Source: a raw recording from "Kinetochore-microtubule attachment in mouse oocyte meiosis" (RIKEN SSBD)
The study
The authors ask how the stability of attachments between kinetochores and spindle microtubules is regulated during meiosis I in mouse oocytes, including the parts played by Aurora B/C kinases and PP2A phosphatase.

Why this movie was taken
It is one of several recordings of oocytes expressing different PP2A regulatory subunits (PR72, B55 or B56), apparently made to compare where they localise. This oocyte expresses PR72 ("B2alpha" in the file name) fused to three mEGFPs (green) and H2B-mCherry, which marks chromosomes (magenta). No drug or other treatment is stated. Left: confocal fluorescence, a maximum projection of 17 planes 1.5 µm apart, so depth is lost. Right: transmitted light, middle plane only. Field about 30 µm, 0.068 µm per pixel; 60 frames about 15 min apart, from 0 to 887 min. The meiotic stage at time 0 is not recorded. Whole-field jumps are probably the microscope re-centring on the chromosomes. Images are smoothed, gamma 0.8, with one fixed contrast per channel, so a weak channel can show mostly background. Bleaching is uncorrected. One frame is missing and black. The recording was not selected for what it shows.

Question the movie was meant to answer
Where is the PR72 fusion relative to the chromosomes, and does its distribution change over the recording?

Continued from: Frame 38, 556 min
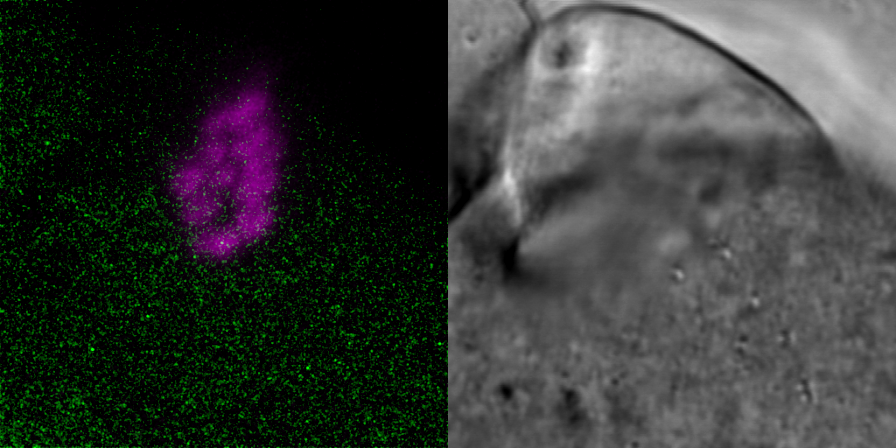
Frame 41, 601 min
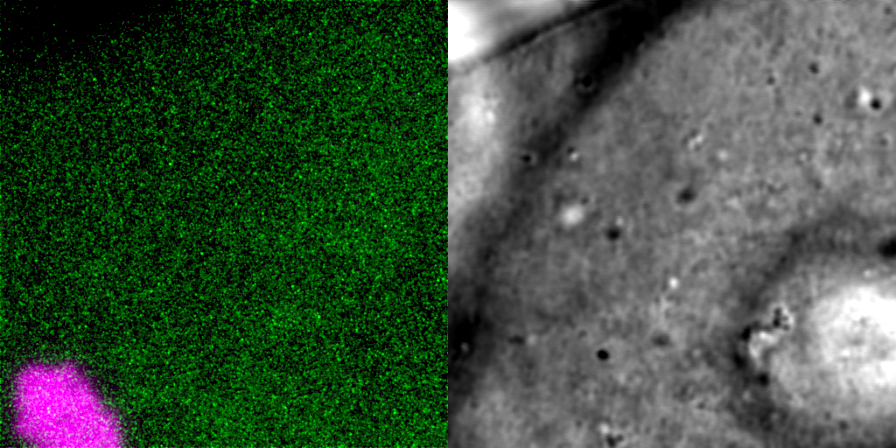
The oocyte now carries its chromosomes in one tightly packed mass, about 9 h 20 min after envelope breakdown, most simply one homologue set gathered after anaphase I. At 571 min the H2B-mCherry mass is forked, about 9 by 7 µm, and lies in granular cytoplasm with its lower end close to a dark fold in the cell border. By 601 min it is brighter and solid, about 7.5 µm wide where visible but cut off by the field edge. Single bivalents do not reappear over at least 45 min, even in bright signal, so defocus does not explain the 556 min mass; companion oocytes stay packed in this way for a similar time after their bivalents disappear. Saturation could still hide internal detail.

A smooth, rounded body lies beyond a dark furrow in the cell border at 586 and 601 min and is probably the first polar body. No partner set is visible, and field jumps prevent certainty that the same set is followed, so segregation is strongly suggested rather than seen.

PR72-mEGFP recovers by 571 min in the granular cytoplasm, so its 556 min weakening was mainly a change in sampled region or depth. It remains diffuse, with pale grains over chromatin matching noise and no distinct foci.

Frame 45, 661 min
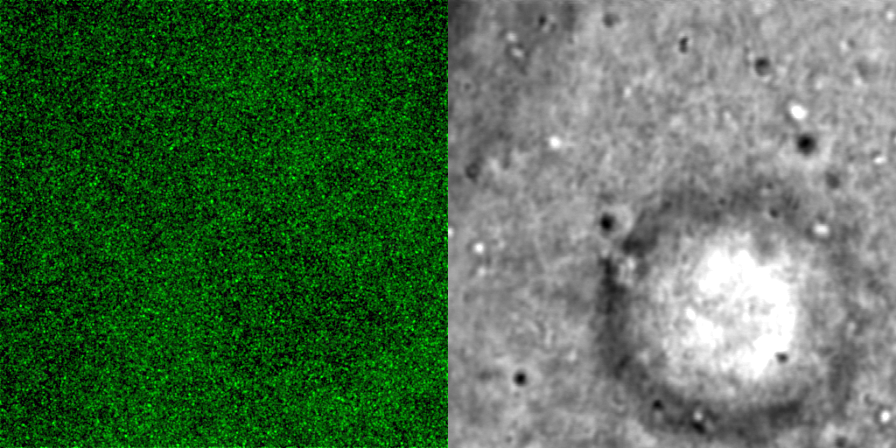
The oocyte's chromosomes have left the imaged volume, so from 616 min its meiotic stage cannot be read. H2B-mCherry vanishes within one interval and does not return, which is too abrupt and complete for decondensation or bleaching of the bright 601 min mass. The inclusion shifts by several micrometres in the direction expected if the field had moved away from the chromosomes; a change of depth or cell rolling probably contributed. In other work, mouse oocytes enter meiosis II without re-forming a nucleus and arrest with chromosomes beneath the cortex, but this cannot be checked here.

What remains is cytoplasm around the inclusion, with granules that cannot be matched reliably between frames. PR72-mEGFP stays diffuse and is about 20% dimmer over the inclusion than around it, again supporting a real cytoplasmic pool. At 661 min it brightens sharply, but transmitted light brightens by about 40% in the same frame, so this is probably illumination rather than a change in PR72. PR72's position relative to chromatin is untested over this interval.

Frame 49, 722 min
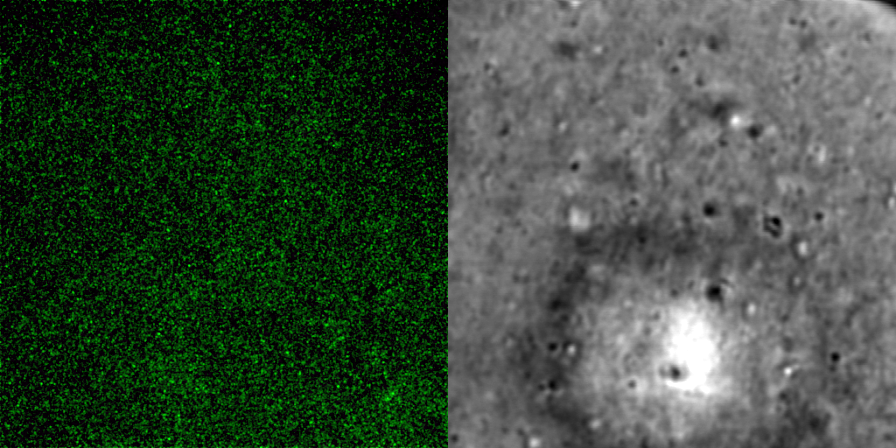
The oocyte's chromosomes remain outside the imaged volume, with no H2B-mCherry signal at any point, so neither the meiotic stage nor PR72's position relative to chromatin can be read here.

PR72-mEGFP stays diffuse in the cytoplasm. Its signal falls by about a third between 661 and 692 min while transmitted light dims too, so much of that loss is probably illumination. It is nearly level at 707 min and falls again by 722 min with little change in transmitted light, which could be bleaching, degradation or a shift in depth. The cell edge returns at 707 and 722 min and the inclusion's outline blurs, so the imaged volume has probably shifted to include less cytoplasm. The arc at 707 min also looks tighter than a mouse oocyte's equator, fitting a section nearer the cell's top or bottom. Signal fades toward the visible edge, again supporting real cytoplasmic fluorescence.

Granules rearrange around the inclusion, but organelle transport cannot be separated from the changing depth or cell rolling.

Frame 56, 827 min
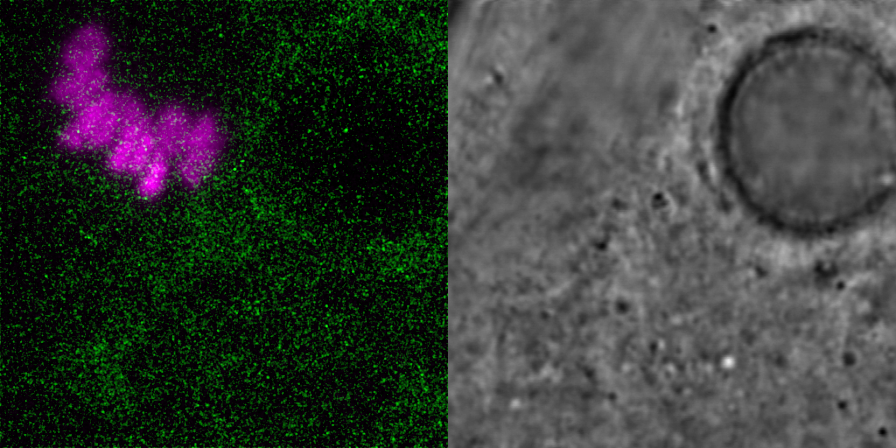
The oocyte probably now holds its chromosomes on a meiosis II spindle, about 13 h after envelope breakdown, when mouse oocytes are usually at metaphase II. H2B-mCherry is absent through 812 min. By 827 min it shows a bent, lobed band about 13 by 4 to 5 µm, shorter and narrower than the meiosis I array and no longer the solid 601 min mass. It covers about 70 µm², against 100 to 125 µm² for the meiosis I array seen from the side at 481 to 526 min, as expected if about half the chromatin has gone. Other oocytes in this dataset shrink similarly when they pass from bivalents through a packed mass to a new plate.

In transmitted light, faint streaks cross the band through a granule-poor zone, as expected for a spindle seen from the side near the cortex. The inclusion snaps into focus at the same step, so the imaged volume moved back to the chromosomes; plate formation itself was not seen. No polar body or partner set is visible here, so the stage rests on the chromosomes themselves.

PR72-mEGFP is sharply depleted over the inclusion and sparse around the chromosomes, consistent with renewed spindle exclusion, although the nearby cell edge contributes. Pale grains are scattered over chromatin without kinetochore-like pairs.

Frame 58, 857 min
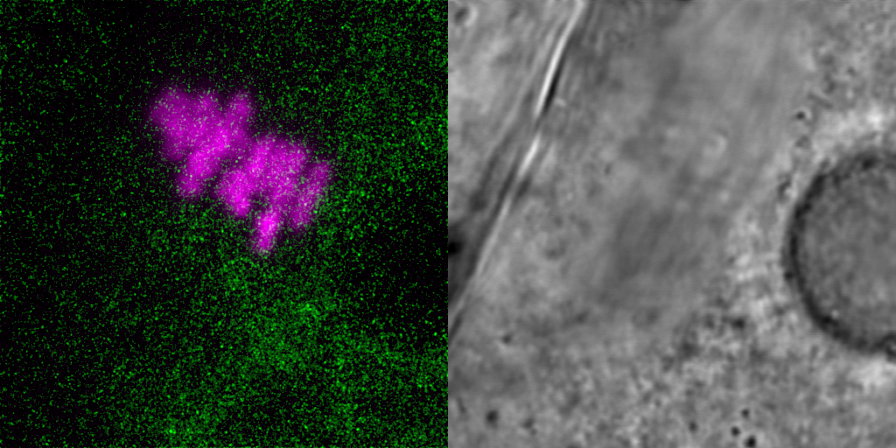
The chromosomes are held across a spindle seen nearly from the side, about 13.5 h after envelope breakdown, most likely in metaphase II. At 842 min the H2B-mCherry band resolves into short rods, many sharing the long axis of the streaked, granule-poor zone, as expected when sister kinetochores are pulled toward opposite poles. By 857 min they overlap again and a notch separates two side-by-side groups. That gap does not divide the chromosomes toward the poles, so it is not anaphase. One short body juts toward one pole, probably imperfectly aligned.

Where rods can be told apart they are mostly about 3 to 5 µm long, shorter than the stretched bivalents of about 6 to 7 µm at 481 min, and the whole set is about 13 µm wide rather than 17. Dyads, the joined sister chromatids left after homologues segregate, would look like this. The spindle zone runs nearly parallel to the straight cell boundary, an arrangement typical of mouse metaphase II. No polar body is identified in this view.

PR72-mEGFP dims at 842 min and recovers at 857 min, but transmitted light dims and brightens with it, so this is probably illumination. PR72 stays stronger in granular cytoplasm than in the spindle zone, and no paired foci mark chromosome ends.

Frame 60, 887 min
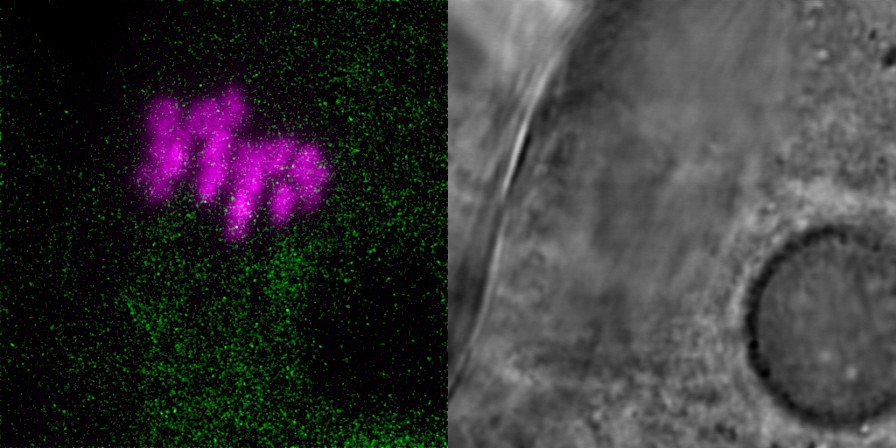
The oocyte still holds its chromosomes on the spindle without separating them, about 14 h after envelope breakdown, as expected for metaphase II arrest, which normally lasts until fertilisation. The H2B-mCherry band, about 13 µm wide, swings by roughly 15 degrees while several bodies resolve into parallel rods lying along the streaked, granule-poor zone. Most are about 3 to 5 µm long, and longer ones look like rods overlapping end to end. The body that protruded earlier may now be the end of one such rod. Gaps run between rods and no poleward sets form, so anaphase II is not visible.

The array's area, about 80 µm², has stayed well below that of the meiosis I array, which supports dyads left after the segregation inferred at 556 to 601 min. The inclusion moves about 6 µm relative to the chromosomes, mostly after 872 min, circling them opposite to the band's turn. The spindle and cytoplasm therefore do not rotate as one rigid body in this view; cytoplasmic flow or cell rolling could contribute.

PR72-mEGFP remains cytoplasmic and depleted over the inclusion. Small brighter patches beyond the chromosomes do not persist in place. Across the recording PR72 entered the nuclear space at envelope breakdown and later became brighter around the spindle than among the chromosomes; no kinetochore recruitment was detected.

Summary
The oocyte began in prophase I, its nuclear envelope keeping most PR72-mEGFP in the cytoplasm. Between 30 and 45 min the envelope broke down, probably through rising Cdk1 activity, and PR72 entered the nuclear space. The condensing chromosomes gathered by 60 min, then opened into an arc by 90 min and separate bivalents by 135 min, as expected when an acentrosomal spindle assembles and pushes them outward. They repositioned for hours, probably as kinetochore attachments were made and corrected. By 361 to 376 min about 20 bivalents formed an evenly spaced disc, probably a metaphase I plate seen along its axis. The array turned together at 436 min and swung toward side view by 481 min.

Homologues probably segregated between 526 and 556 min, about 8.5 h after envelope breakdown, across a missing frame. The bivalents gave way to a compact mass (556 to 601 min) beside a probable polar body, as in companion oocytes that segregate. Chromosomes were outside the imaged volume from 616 to 812 min. From 827 to 887 min short rods lay across a streaked spindle zone in a smaller array (70 to 81 µm², against 100 to 125 µm² at 481 to 526 min), most likely at metaphase II. Separation itself was not seen.

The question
PR72-mEGFP is cytoplasmic, with no detectable enrichment on chromosomes or kinetochores. Well-separated bivalents give the best test: PR72 spots are no commoner on chromosomes than around them, whereas B56 in a companion oocyte shows clear chromosomal foci in meiosis I under the same measurement.

Its distribution changes twice. It enters the nuclear space at envelope breakdown (45 min). Then, after being even from 120 to 210 min, it becomes brighter around the spindle than between the bivalents, by about 15% at 301 min and nearly 30% at 376 min; companion PR72 oocytes show the same. It also stays weaker in the spindle zone at 481 and 887 min, although the cell edge contributes late.

Overall PR72 signal falls strongly over the recording, and bleaching, degradation and depth are not separated. Abrupt steps (421, 661, 842 to 857 min) follow transmitted-light brightness, so they are probably illumination. Noise, projection and 15 min sampling could hide weak or brief recruitment. Anaphase was missed, and chromosome association cannot be assessed from 616 to 812 min.

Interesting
1. PR72 builds a shell around the spindle (301 to 376 min, then a bright band in granular cytoplasm at 436 min). It may simply be excluded from the spindle, or may travel with endoplasmic reticulum, which is known to form a dense ring around the meiosis I spindle [PMC3637269]. Confidence is moderate to high for the pattern, low for the cause. An mEGFP-only control and an endoplasmic reticulum marker would separate these.

2. The chromosome array turned about 10 degrees at 436 min without the inclusion. The spindle may rotate within the cytoplasm, driven by actin or flow. Confidence is moderate for coherent turning and low for cause. Tubulin and actin markers, with cytochalasin treatment, would test it.

3. Larger H2B-mCherry bodies mostly occupied the rim of the 361 to 376 min disc, with smaller ones inside. Large chromosomes also tend toward the periphery in some mitotic plates, perhaps through size-dependent outward forces. Confidence is low to moderate, since orientation alters apparent size. Three-dimensional volume measurements across many oocytes, with chromosome-specific labels, would test it.

